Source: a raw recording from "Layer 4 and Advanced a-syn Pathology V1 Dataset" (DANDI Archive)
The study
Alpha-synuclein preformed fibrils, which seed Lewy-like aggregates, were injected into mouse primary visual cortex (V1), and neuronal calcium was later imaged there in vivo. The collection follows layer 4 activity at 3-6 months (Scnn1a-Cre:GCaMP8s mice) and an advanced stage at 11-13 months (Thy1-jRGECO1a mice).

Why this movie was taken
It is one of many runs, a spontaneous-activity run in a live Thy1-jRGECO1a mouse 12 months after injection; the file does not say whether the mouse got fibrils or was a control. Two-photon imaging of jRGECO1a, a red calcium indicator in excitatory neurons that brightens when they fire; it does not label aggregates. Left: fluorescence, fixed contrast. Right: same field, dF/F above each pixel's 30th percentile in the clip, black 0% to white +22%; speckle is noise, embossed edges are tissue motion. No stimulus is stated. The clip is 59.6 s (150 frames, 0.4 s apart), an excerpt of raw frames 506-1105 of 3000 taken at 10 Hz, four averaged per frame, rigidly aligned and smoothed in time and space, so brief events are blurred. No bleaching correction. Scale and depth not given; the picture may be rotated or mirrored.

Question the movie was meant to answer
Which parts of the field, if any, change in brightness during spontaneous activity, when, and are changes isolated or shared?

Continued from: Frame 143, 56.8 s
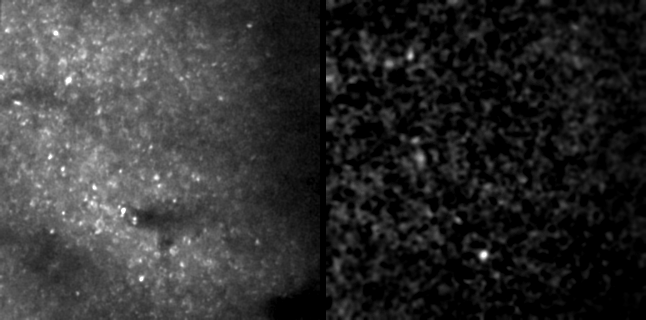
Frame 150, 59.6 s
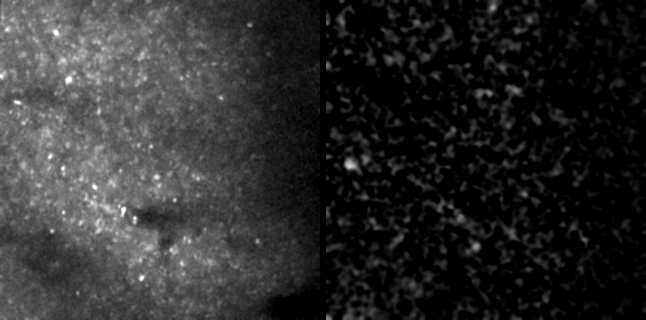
The network falls into another quiet trough, then the edge cell leads the recovery. Most cells joined at 56.8 s are weak or lost by 57.2 s, though the one by the vessel branch is still clear, and nearly the whole field is at or below baseline by 57.6 s. The tissue has lost over 5% while the steady puncta keep their own light, so loss of shared drive is likelier than a change in illumination or blood overhead. One of the strongest cells of the opening frame fires briefly at 58.0-58.4 s. The edge cell first active near 2.8 s is faint at 58.4 s, strong by 59.2 s and still strong at 59.6 s while the neuropil dims again, so sustained spiking is likelier than general brightening. The tissue slips slightly sideways in the last 0.8 s, so thin streaks then are uncertain.

Over the minute, about a dozen compact sites account for most transients, each active three to ten times, mostly for one to three seconds, on its own schedule. More of them tend to be active when the neuropil is high, so they appear to share a weak common drive. Tissue brightness also declines by about 7% while steady puncta do not, as indicator bleaching would produce, although falling average activity could contribute. Nothing here shows whether alpha-synuclein matters.

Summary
Excitatory neurons in the visual cortex of an aged mouse fired spontaneously. Spikes admit calcium, which brightens jRGECO1a until pumps and exchangers clear it. Most activity came from about a dozen compact cells or processes that were reused through the minute, three to ten times each, mostly for one to three seconds. An edge cell, for example, fired near 2.8, 6.8 and 59.2 s, and a cell past the vessel shadow fired at 0, 5.2, 23-25, 30-33, 34.4 and 56.8 s. Broad neuropil rises of 7-12% peaked near 8.4, 11, 13.6 and 17.6 s, with smaller ones near 20.6, 23, 27.2, 49-50, 54 and 56.4 s, and troughs between them. Small groups overlapped at 5.2, 13.6, 30.0, 38.8, 46.0, 49.2 and 56.8 s, in changing combinations. During the broad swings the steady puncta kept their own light to within about 3% while the tissue changed by 3-10%, so changing neuropil calcium is likelier than illumination or blood overhead. The tissue also dimmed slowly, by about 7% over the minute, as bleaching would produce; this makes late frames look darker and quieter than they were.

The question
Small sites across the better-lit tissue change, and most of their changes are isolated or only partly overlapping: at 7.2, 25.6, 45.6 and 59.6 s sites stand out while the neuropil is low. Broad changes are shared across the field (8.4, 14.4, 57.6 s), and more sites are active when the neuropil is high, so isolated firing rides on a weak shared drive. Large groups of sites were not clearly more frequent than their separate activity would produce by chance. Lateral movement was small and uniform; depth changes were not measured directly. Cells cannot always be told from dendrites, smoothing blurs timing, and the dim area is poorly sampled. Without the treatment or a comparison, nothing here bears on alpha-synuclein.

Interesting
1. A few cells carry most of the activity, and close neighbours fire apart as well as together: the cells past the vessel shadow, and a pair that alternates and then joins at 52-56.8 s. This favours separate neurons over branches of one, with moderate confidence. Faster volumetric imaging with a structural label could settle it.

2. Two distant sites rise together at 49.2 and 56.8 s, which looks like an ensemble, but over the minute they are active together no more than expected from independent firing. Activity of the sites as a group does follow the neuropil modestly. All 3000 raw frames, tested against time-shifted traces, would show whether any ensemble exists.

3. Early broad rises recur every 2-4 s, and later opposite regions seesaw by 1-3% (27.6-34.0 s). In other work on mouse V1, neuropil fluctuations are coherent over at least 200 micrometres and depend on brain state [PMC5519560]. Fluctuating arousal or regional input would fit here. Pupil, locomotion and local field potential recordings, with a diffuse calcium-insensitive reference fluorophore, would test this against slow changes in depth.

